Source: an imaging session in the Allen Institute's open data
# VIP cells in an impatient mouse: a rise before uncued licks, and deep cells that peak after shallow ones

Before any picture had appeared, this mouse was already licking. It faced a blank grey screen and tried the dry water spout about every four seconds. About a second and a half before these attempts, while the animal sat still, a class of inhibitory neurons in a higher visual area began to climb. Once pictures were flashing, the climb was gone and their activity ebbed before a lick.

These were VIP cells, named for the vasoactive intestinal peptide they make. They are often described as carrying one broadcast signal for running or arousal. In this session they were most active when the mouse had abandoned its task and begun to run, yet a repeated film nearly silenced them while it kept running. Shallow and deep cells also peaked at different moments of each picture cycle.

## The circuit and the experiment

Other work has established that VIP cells mainly inhibit somatostatin cells, which in turn inhibit the excitatory pyramidal cells. Active VIP cells can therefore release a brake on the cortex. They receive direct cholinergic input from the basal forebrain and are recruited by running (Fu et al., 2015, eLife). Somatostatin cells inhibit them back, so the two classes compete (Millman et al., 2020, eLife). Experience matters too: new pictures drive VIP cells, whereas familiar pictures suppress them and leave them ramping up in the gaps (Garrett et al., 2020, eLife).

Here, two-photon calcium imaging followed 83 VIP cells in one six-month-old male mouse for 75 minutes. Of these, 49 lay in primary visual cortex (V1) and 34 in the neighbouring lateromedial area (LM), at three depths in each area between 81 and 316 µm. Activity is given as the percentage rise of fluorescence above a moving baseline (ΔF/F), which understates steady activity, and differences between such values as points.

The head-fixed mouse was free to run on a wheel. A natural picture flashed for 0.25 s every 0.75 s, and a lick after the picture changed earned water. Licking early postponed the change. Occasionally a flash was skipped. The mouse knew the task, but this was its first day with these eight pictures. Five minutes of grey screen came before and after the hour of task, and ten showings of a 30 s film ended the session.

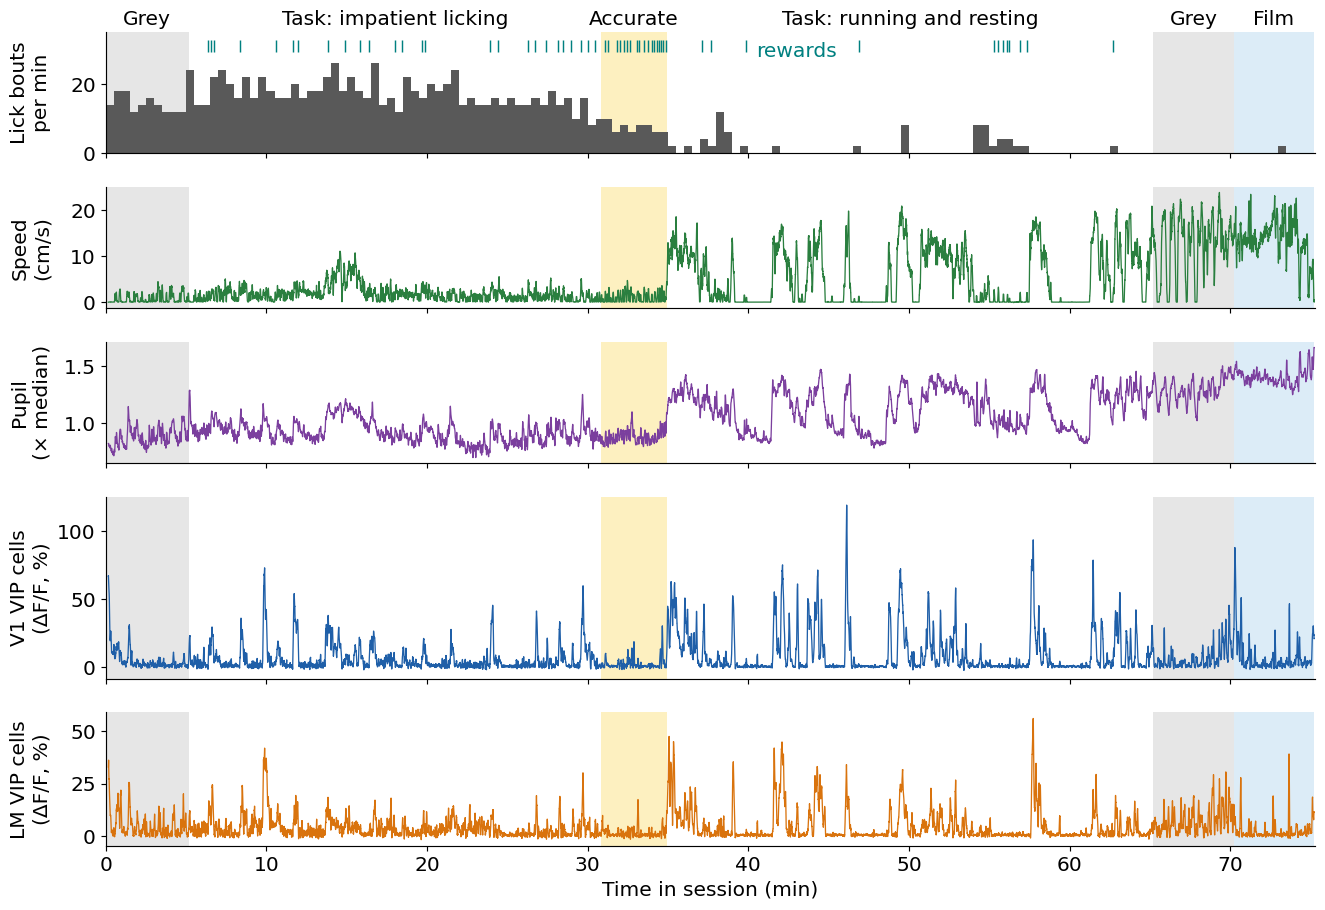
The mouse went through three phases. For the first 26 minutes of the task it licked about every 3.4 s and spoiled 425 of 459 trials, so that one picture stayed for as many as 311 flashes. Then, for four minutes, it mostly waited, and caught 18 of 19 changes. At minute 35 of the session it largely gave up and began to alternate between running and resting. The same cells thus met the same pictures in very different states.

## LM cells rise before a lick that nothing cued

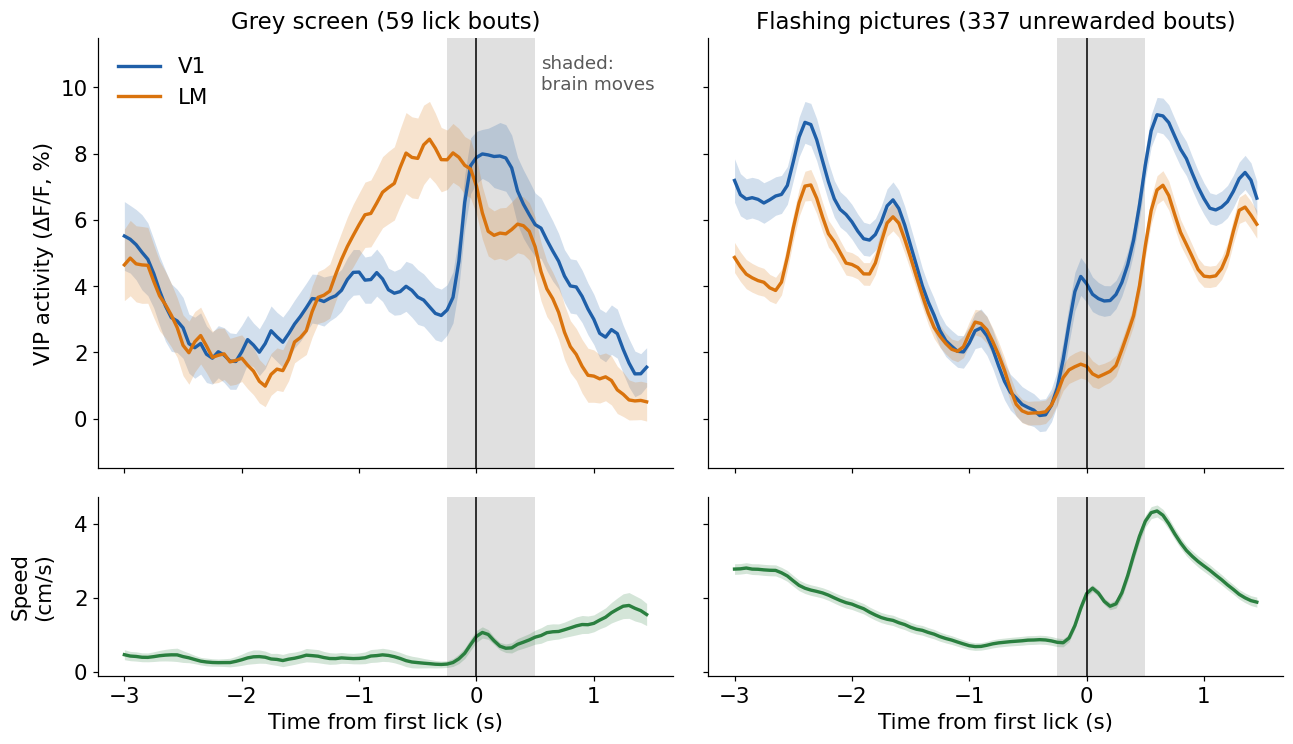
On the opening grey screen, LM cells climbed from about 1.5 s before the first lick of a bout and peaked about 0.5 s before it. Across 59 bouts that followed a pause of at least two seconds, their activity in the last second or so stood 5.4 points above its level two seconds before the lick. All 34 LM cells rose on average, and 17 did so reliably compared with time-shifted licks. V1 cells rose by only 1.8 points, reliably in 7 of 49. The LM rise was a tendency and not a fixed prelude: it appeared before 41 of the 59 bouts.

Locomotion does not explain it. In the 49 bouts with the wheel at rest beforehand, the rise was 6.6 points. The pupil was narrowing at the time. Licking did jolt the brain, but only from about 0.25 s before contact, after the rise had peaked; the sharp V1 jump at that moment may be an artefact. Nor were the cells simply recovering from the previous lick. With elapsed time, speed, pupil and brain motion allowed for, LM activity was still 4.2 points higher just before a lick (95% interval 2.4 to 6.1). Thirteen LM cells kept a reliable rise when the glow of the surrounding tissue was fully subtracted.

During the task there was no such rise. Before 337 unrewarded bouts, 82 of 83 cells declined, by 4.2 points in LM and 5.8 in V1. Most of this dip was the ebb of activity after the previous lick and the steps that followed it. With movement, pupil and timing allowed for, only about one point remained in each area. The flashes now also paced the licks, with 43% of the impatient bouts starting 0.30 to 0.45 s after a picture appeared, where chance gives 20%.

The rise is therefore not a general command to lick. One guess is that LM receives more of a top-down signal of expectation than V1 does, and that this shows only when no picture drives the cells. An early wave of arousal that reaches the pupil later, or small face movements that the wheel cannot register, could also produce it.

## Running opens the cells to pictures, but does not mark good performance

In the last half hour of the task, VIP cells averaged 17.4% ΔF/F while the mouse ran and 0.7% while it rested. Measured from their resting level instead, they brightened by 44% in running. All 83 had higher ΔF/F in running, and 81 remained more active with the surrounding glow fully subtracted. The contrast recurred in each ten-minute stretch. A wide pupil was not enough: at similar large pupil sizes, the cells averaged 14.7% ΔF/F in running and about 2% in brief stops.

Running also enlarged the visual signal. The rise with each flash grew from 1.0 to 4.6 points. Population activity identified which of the eight pictures was showing on 69% of flashes during running and 21% at rest, judged on stretches held out from training, against 12.5% by chance. From the rise per flash alone, the figures were 56% and 29%. These cells carry specific visual information along with the state signal.

Their activity did not follow success in the task. During the four accurate minutes they averaged only 2.4%. During running, when they were several times as active, the mouse answered none of 77 changes. At rest, with the cells almost silent, it still answered 11 of 75. This mouse could detect changes without sustained high VIP activity, although brief responses to the changes themselves remained.

The cells also followed the start of a run, and slowly. Across 13 running bouts, V1 cells reached half their rise roughly 2 s after speed did, and LM cells roughly 3 to 4 s after. The pupil, if anything, led speed by a second or so. The order of the two areas is tentative, since LM came later in only 8 of the 13 bouts. Such lags fit a slowly building modulator, perhaps acetylcholine, that brings the cells near threshold so that visual input can fire them. No transmitter was measured here.

## Shallow cells answer the picture, deep cells its disappearance

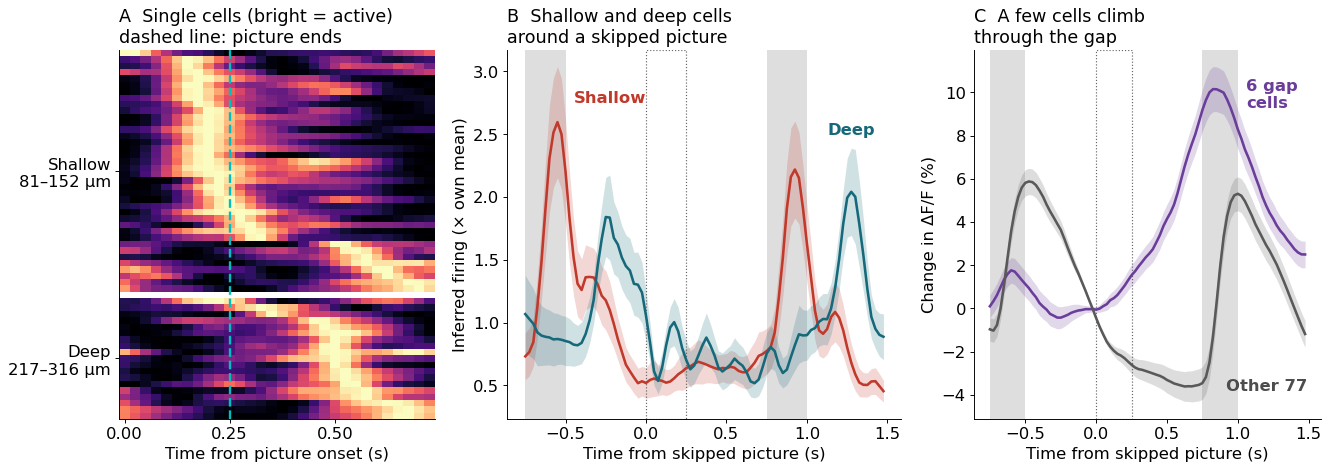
Over the whole task, 76 of the 83 cells followed the flash rhythm, and 57 did so reliably within the running periods alone. In running, their inferred firing fell into two timing groups that largely followed depth (panel A). Of 38 rhythmic cells at 81 to 152 µm, 29 peaked with the picture, at a median of 0.20 s after onset. Of 19 at 217 to 316 µm, 16 peaked in the grey interval, at a median of 0.51 s, about a quarter of a second after the picture vanished. Eleven of these stayed late with the surrounding glow fully subtracted. The groups overlapped, as the picture-driven shallow cells still fired at over half their peak rate when the deep cells peaked.

Depth mattered more than area. Late cells made up 7 of 8 deep rhythmic cells in V1 and 9 of 11 in LM, and picture-driven cells peaked at about 0.2 s in both. The deep population favoured the interval for all eight pictures, and the shallow population favoured the flash for seven.

Skipped flashes show what drives the late peak (panel B, where grey bars are pictures and the dotted box is the missing one). A cell anticipating the next picture should keep climbing when that picture fails to come. As a group, the deep late cells did not. When a flash was skipped during running, their inferred firing in the late window fell by 55%, and it recovered after the next real flash. The late peak is thus mainly an after-effect of the picture.

The split depended on conditions. In the first half of the task, when the mouse mostly shuffled in place, only 7 of 20 rhythmic deep cells peaked late, against 3 of 45 shallow ones. Cells nonetheless kept their rank from picture-preferring to interval-preferring between the two halves (correlation 0.79). Running and growing familiarity arrived together, so either could have strengthened the late peak.

A plausible mechanism is that a picture both excites VIP cells and recruits somatostatin cells against them. Excitation would win near the surface, while deeper cells would be held down and rebound when the picture ends. Excitatory input tuned to picture offset would look the same. The two groups need not be different molecular types, since fine inhibitory subtypes are reported to differ in state dependence more than in sensory responses (Bugeon et al., 2022, Nature). Either way, disinhibition from the two groups would peak about 0.3 s apart.

## A handful of cells already climb through the gaps

Ramping during a skipped flash is the known signature of familiar pictures, and as expected on a first day, the population as a whole did not ramp. About six cells did (panel C). Three lay in V1 and three in LM, all in the shallowest sampled depth of their area, although the group has no sharp edge and one deep LM cell also brightened through the gap. Across 156 skipped flashes, the six rose by 7.4 points late in the gap while the other cells fell by 3.4. They peaked near 10 points, just after the next picture arrived, and then declined. The three most reliable could be picked from half of the gaps and confirmed in the other half.

These cells needed little experience of the new pictures. Their ramp was already 6.5 points in the first 15 minutes. It also persisted at rest, at 7.5 points against 10.5 in running. At rest the separation from other cells was less clean, as those too showed an irregular rise of about 3 points.

The end of the task suggests what they signal. When the flashes stopped for good, five of the six fired 2.4 to 3.9 times as much as during the task, comparing running with running. The sixth, which had the largest ramp, fired less. So did the typical other cell, at 0.36 of its task rate, though its steady fluorescence signal fell by only a quarter. A preference that lasts through minutes of grey screen is hard to read as surprise at one missing picture. More probably, pictures suppress the five and any long blank releases them, in keeping with the known suppression of VIP cells by high contrast (Millman et al., 2020).

## Repetition wears the response down in half a minute

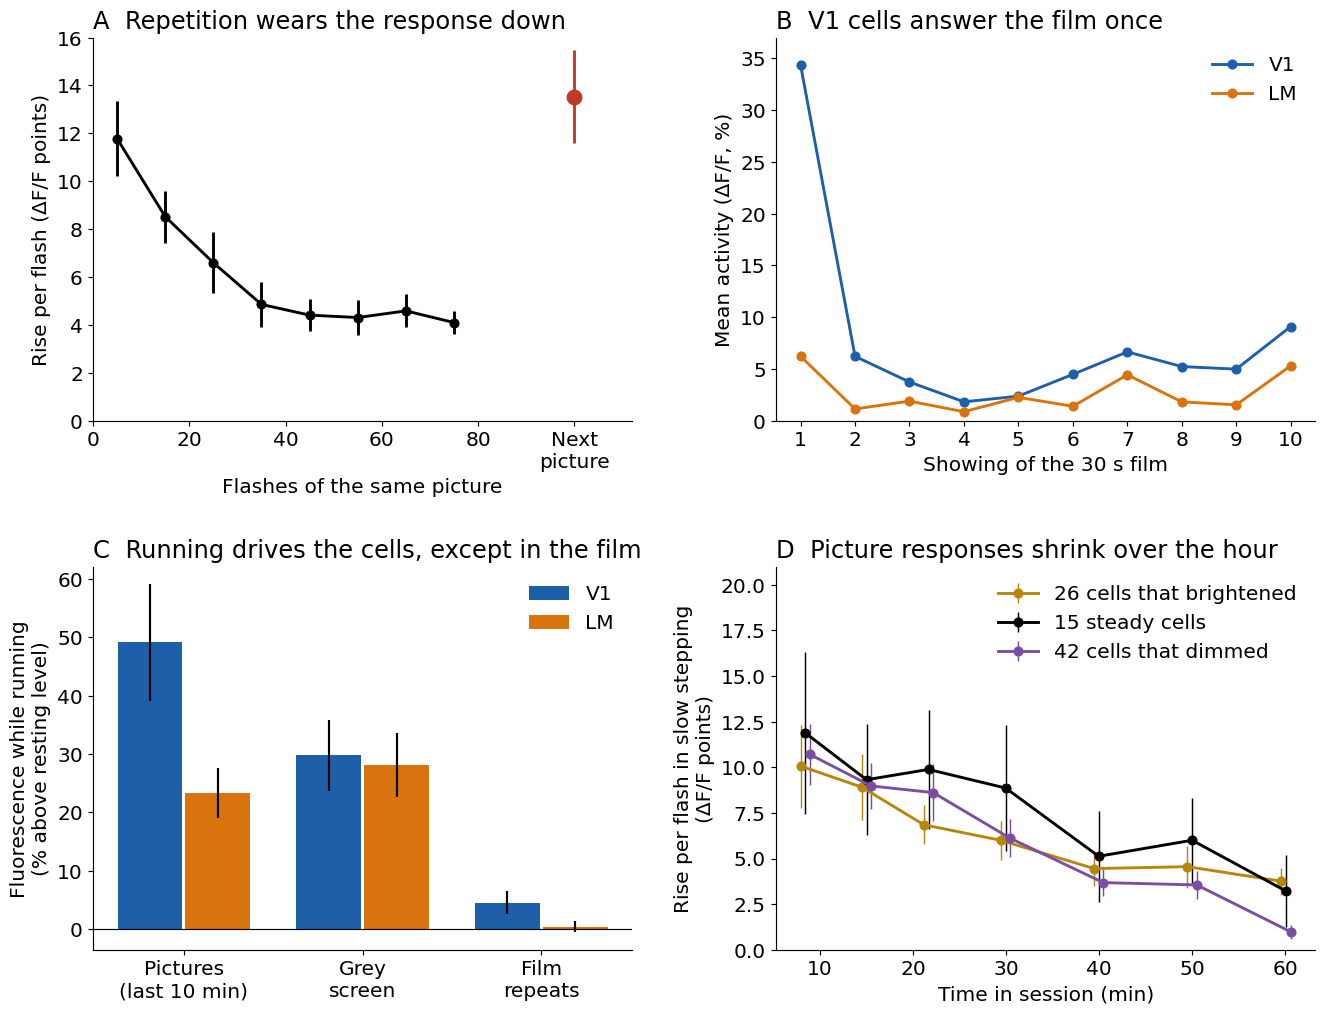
The mouse's impatience created an experiment that the task does not normally offer: ten stretches in which one picture repeated at least 80 times. In all ten, the response weakened (panel A). The rise per flash fell from 11.6 points over the first ten flashes to 4.3 over flashes 41 to 80, levelling off after about 25 s. The next picture, which each time also brought a reward, restored it to 13.4, so the cells had not simply tired.

Falling arousal accompanied the decline, as most stretches began with a reward and the pupil then narrowed by about 12%. But 6.4 points of the roughly 7-point drop remained with pupil and speed allowed for. Reward was also unnecessary for a response to change. During running, when the mouse ignored the task, a changed picture evoked 9.7 points against 3.0 for the flash before it.

The likely source of this fast decline is adaptation in the picture-selective excitatory cells or synapses that feed VIP cells. Its consequence would be that disinhibition favours whatever has recently changed.

## A repeated film cancels the effect of running

The film gave the clearest limit on the running signal (panel B). V1 cells went from 18% in the last half minute of grey to 34% during the first showing, then collapsed to 6% during the second. Activity fell in 46 of the 49 cells, and averaged 5% over the nine repeats. Speed was 13.8 cm/s in the first showing and 13.9 in the second, and the pupil narrowed by only 5%. LM cells had no such opening surge, falling from 12% on grey to 6% and then about 2%.

Running needed no picture to keep the cells active (panel C). While the mouse ran, fluorescence stood 39% above its resting level in the last ten minutes of the task, 29% above it on the final grey screen and only 3% above it during the film repeats. From grey to film, 77 of 83 cells fell at nearly unchanged speed. The drive had not obviously run down. Activity waned by about a third within long runs during the task, but it grew during the two-minute run on grey that led into the film.

Visual input thus seems able to override the drive that comes with running. Other work likewise finds that the effect of running on this circuit depends on the stimulus (Dipoppa et al., 2018, Neuron). Continuous full-screen imagery may let somatostatin cells win the competition, once the surge at the switch has passed. The first showing does not demonstrate novelty, because the protocol ends other sessions with the same film.

## Picture responses shrink over the hour

A slower decline ran through the whole task (panel D). Comparing moments of slow stepping, at 2 to 5 cm/s, the rise per flash fell from 9.2 points in the first 20 minutes to 3.5 in the last half hour, and it fell in 81 of 83 cells. It also fell at rest, from 3.1 to 1.0, and in running, from 9.0 to about 4. The decline was gradual and began while the mouse was still licking eagerly. Growing familiarity is the obvious candidate, although waning thirst and engagement could do the same.

Seventeen cells had lost more than half their firing to pictures even in the late runs, which raised firing in most others. They look like a subtype that reports novelty, but most probably slid out of focus. Fifteen of them also lost more than a third of their resting brightness, while 26 cells grew at least half again as bright, as expected when tissue drifts through the focal plane. Across all cells, the change in firing tracked the change in brightness (rank correlation 0.70).

Drift does not explain the general decline. The rise per flash roughly halved in the 15 cells of steady brightness and in those that brightened. Nor can slow drift readily create contrasts that span seconds to minutes. The depth difference also appeared among steady cells, where all four rhythmic deep cells peaked late, against one of six shallow ones.

## What this session adds

In this one mouse, VIP cells shared a strong dependence on running and a fading response to new pictures, but differed in when they fired. During running, shallow cells mostly marked a picture's arrival, deep cells its departure, and a handful its continued absence. LM cells, more than V1 cells, rose ahead of an action that nothing on the screen had prompted. Somatostatin and pyramidal cells were not recorded, so the effect on the rest of the circuit remains an inference. If VIP cells release the brake here as they do elsewhere, they do so at particular depths and moments, and most strongly when a moving animal sees something change.

